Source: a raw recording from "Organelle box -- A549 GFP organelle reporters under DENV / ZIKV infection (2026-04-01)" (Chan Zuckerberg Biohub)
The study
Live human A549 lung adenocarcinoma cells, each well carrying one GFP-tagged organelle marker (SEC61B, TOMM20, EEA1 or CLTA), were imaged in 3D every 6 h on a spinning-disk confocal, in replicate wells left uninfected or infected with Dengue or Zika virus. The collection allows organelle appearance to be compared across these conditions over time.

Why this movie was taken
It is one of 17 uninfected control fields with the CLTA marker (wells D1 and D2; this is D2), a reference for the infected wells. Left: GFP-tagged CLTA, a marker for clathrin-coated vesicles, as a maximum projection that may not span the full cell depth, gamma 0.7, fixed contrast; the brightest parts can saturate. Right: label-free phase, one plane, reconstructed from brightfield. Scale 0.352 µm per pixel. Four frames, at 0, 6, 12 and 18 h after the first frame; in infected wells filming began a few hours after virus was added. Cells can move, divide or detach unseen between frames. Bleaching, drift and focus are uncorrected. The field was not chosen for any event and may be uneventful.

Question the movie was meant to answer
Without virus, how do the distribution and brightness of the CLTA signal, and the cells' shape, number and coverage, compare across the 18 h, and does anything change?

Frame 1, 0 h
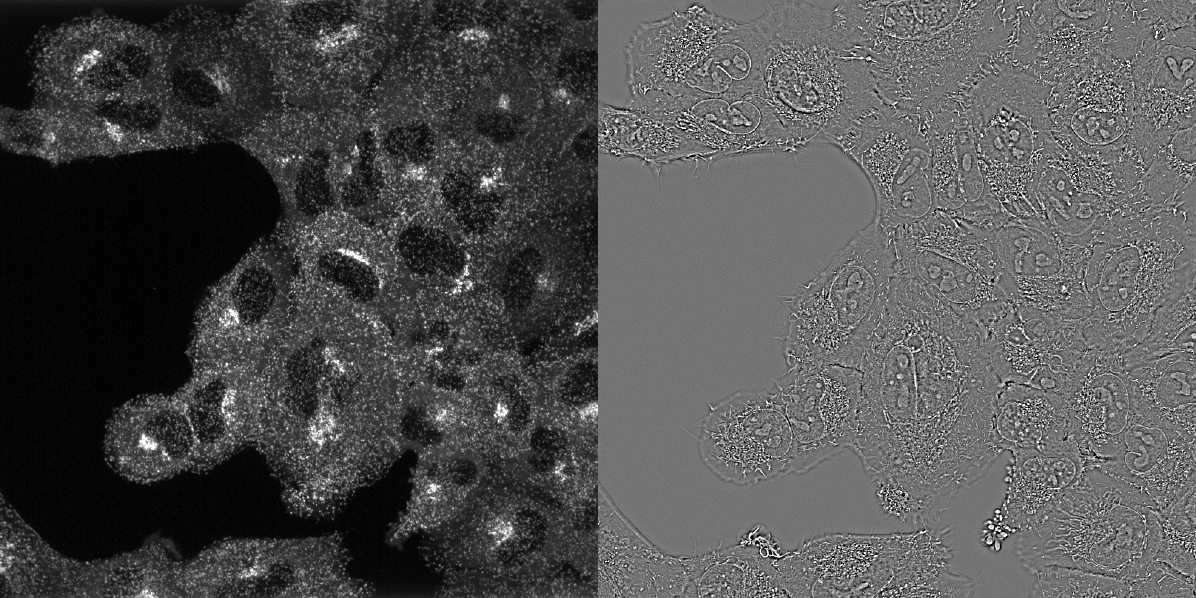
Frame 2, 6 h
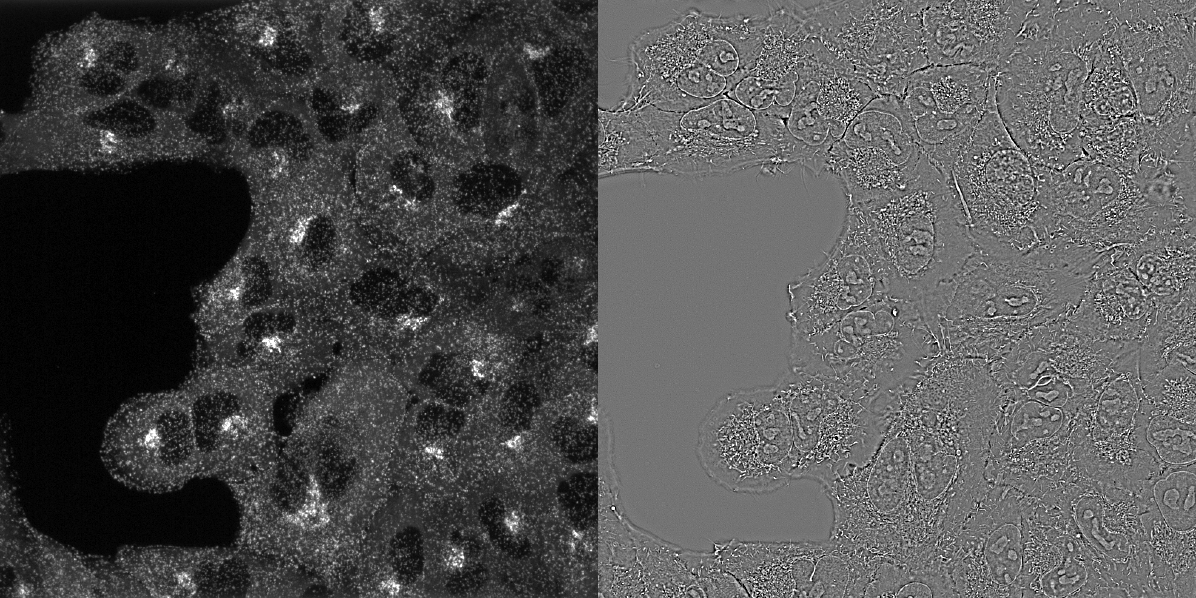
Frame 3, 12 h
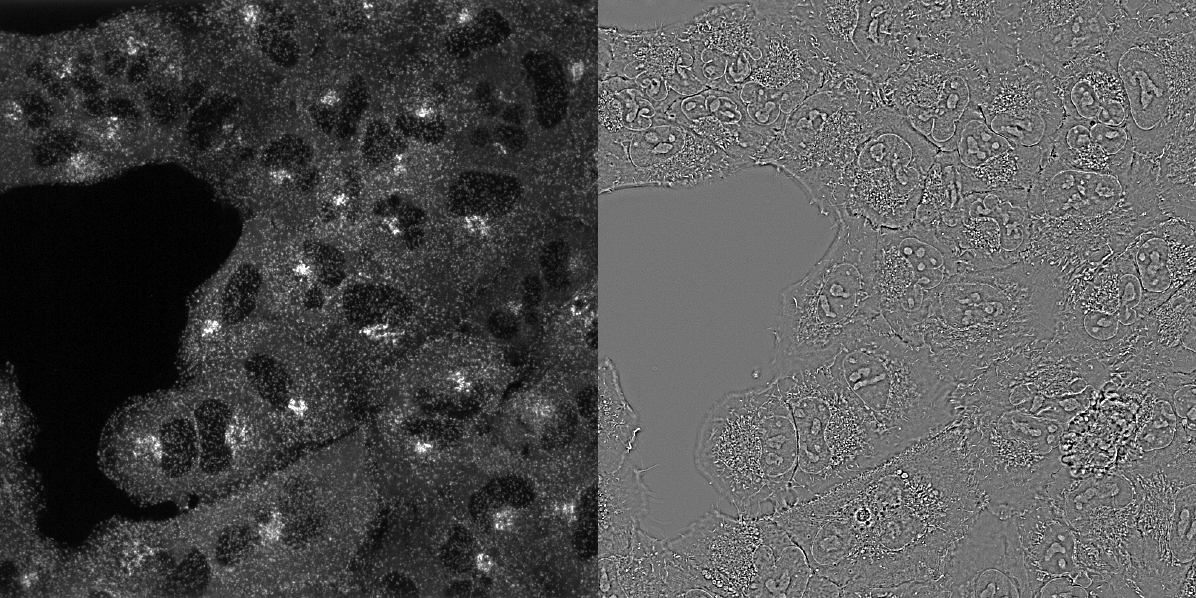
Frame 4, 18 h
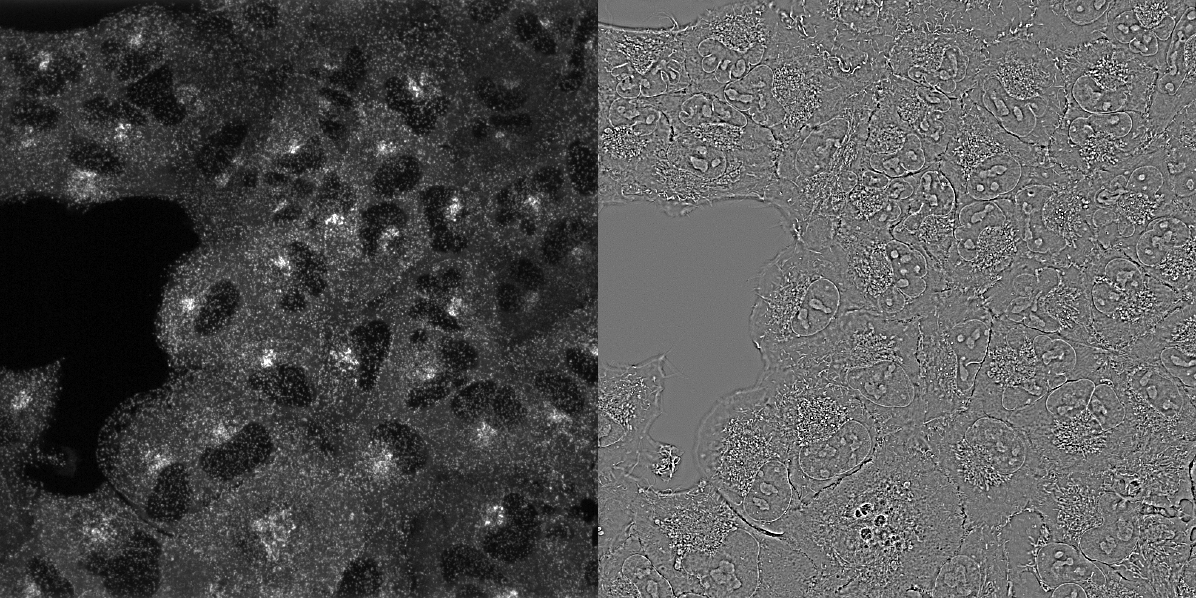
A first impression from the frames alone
Large vacuoles multiply beside a loosening CLTA cluster in an uninfected cell. A phase-distinct vacuole about 5 µm across, excluding CLTA, appears beside the cluster at 12 h. Several of about 4 µm are grouped there at 18 h, while the compact CLTA cluster becomes a broad, speckled, lower-contrast patch. No other cell in the field shows a comparable group. Swollen endolysosomes, macropinosomes or stress-related vacuolation could explain this. The simultaneous loosening suggests displacement or dispersal of trans-Golgi/endosomal clathrin. Without virus, it shows that vacuolation alone is not evidence of infection.

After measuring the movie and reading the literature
One untreated cell grows several large vacuoles
In one uninfected lung cancer cell, a single bubble about 5 micrometres wide at 12 hours is followed by at least four visible ones at 18 hours beside a clathrin-rich region, but that region's apparent loosening is mostly a return to the size it had before any bubble was seen.

What could not be tested comes first: no endosomal, lysosomal, Golgi or fluid-uptake marker is present, phase is one plane, GFP is a projection, and six unseen hours separate frames. Compartment, cause and any effect on clathrin are inference. The claim covers one cell.

In that cell, beneath the projecting pair, one granule-containing, phase-dark, bright-rimmed body about 4.7 µm wide is present at 12 h, and at least four of about 3-4.5 µm at 18 h. Their dark interiors suggest dilute fluid rather than lipid. As a group their cores are poor in clathrin light chain: 0.43 of surround at 12 h, mean 0.64 at 18 h, below every shifted control (minimum 0.73). Individually only 2 of 5 pass a 1% null; the others are marginal or not separately convincing. Projection tends to fill holes, so it is unlikely to have created them; it could have hidden others. The single phase plane could have produced the apparent increase in number.

The cluster part is weaker. From 12 to 18 h its radius grows from 4.2 to 6.0 µm, the largest rise among 34 automatically paired clusters, but falls of 1.5-2.5 µm occur in five others. The presumed same cell had an equally broad cluster at 0 and 6 h, before vacuoles were visible, and 18 h matches the field median. Twelve analysis settings preserve this pattern in most cases, but a wide window with a loose threshold removes the spreading. Contrast falls mainly before 18 h, and the brightest area does not change. Nuclei fade in both channels at 18 h, so altered cell height or position in the projected depth could broaden the cluster. Perforation is plausible; dispersal is not supported.

A comparable group is absent from 5 of 5 other movies, three uninfected, one Zika and one dengue. A single vacuole-like body beside a CLTA cluster does recur, in 1 of 5: uninfected well D1, in all four frames, with a clear CLTA dip at 0 h and a weaker one later, and a cluster that stays compact. Single vacuoles therefore need not accompany loosening. Infected wells were sampled too thinly to compare rates.

The best explanation is sporadic enlargement of endolysosomes or matured macropinosomes; digestion of engulfed debris is the main rival, since debris and an apparently dying cell were nearby. No paper accompanies the dataset (searches 17, 24). The nearest opened paper, PMC9267113, shows drug-induced macropinosome-derived vacuoles in A549 cells; constitutive macropinocytosis and slow LAMP1-positive vacuoles are also in print. What remains is an untreated single-cell example, of low interest.

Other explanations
Not mutually exclusive; percentages are judgements.
(1) Engulfed debris or apoptotic fragments being digested, about 20%. FOR: debris at 0 h near (160,535) and (400,530); a rounded granular, apparently dying cell at 12 h near (510,430), gone at 18 h; granules inside the vacuoles. AGAINST: mainly phase-dark interiors; uptake not seen.
(2) Geometry or focus change reveals vacuoles already present and broadens the projected cluster, about 30% as a contributor. FOR: nuclei fade in both channels at 18 h; one phase plane. AGAINST: vacuoles are sharp and coincide with CLTA holes.
(3) Debris or droplets above the cell, about 5%. AGAINST: CLTA holes, since material above would not remove signal from a maximum projection, although it could scatter light.
(4) Lipid droplets, about 3%. AGAINST: high refractive index should appear bright here.
(5) Different cells at 12 and 18 h, about 10%. AGAINST: neighbouring pair, outline and diffuse GFP persist.
(6) Early stress or methuosis-like death, about 10%. The cell is still spread when filming ends, so untested.

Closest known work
Nearest opened: PMC9267113 (passages read): A549 cytoplasmic vacuoles of macropinosome origin seen by phase contrast and Lucifer yellow; differs in being Jaspine-B-induced, and no CLTA appears in the passages read. PMC4329815 (passages read): review; macropinocytosis is constitutive in many cells and vacuoles mature to Rab7/LAMP1-positive late endosomes; mainly induced, extreme vacuolation. PMC11599563 (passages read): vacuoles growing over hours, LAMP1-positive, with an indication that some was discernible before treatment; differs in cells (3T3, HeLa, chondrocytes) and hypotonic trigger. PMC10720203 (not opened, opening only): Nutlin-3a methuosis-like death in KRAS-mutant lung cancer cells. PMC7448217 (not opened, opening only): airway epithelial cells ingest apoptotic cells. What is left as new: only a single untreated-cell example with a CLTA reporter.

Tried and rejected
My first draft said isolated dark bodies in un1_4 have no CLTA hole; measurement showed a dip at 0 h, so that statement is withdrawn. The pair near (399,358) in un1_4 and the DENV1_2 body at (253,217) show no hole (0.79, 0.92, 0.88). Template detection over all 24 frames recovers the target (77 at 12 h; 96-108 at 18 h) but also fires on debris and edges, so its counts were not used. Segmenting all CLTA clusters gave about 100 objects per frame, mostly puncta, and was discarded. Two hand-tracked neighbours changed radius by at most 0.14 µm from 12 to 18 h but their areas fell by 40% and 14%, so area alone is noisy. Saturation is 0.14% to 0.05% of GFP pixels and does not make holes; gamma was inverted before measuring.

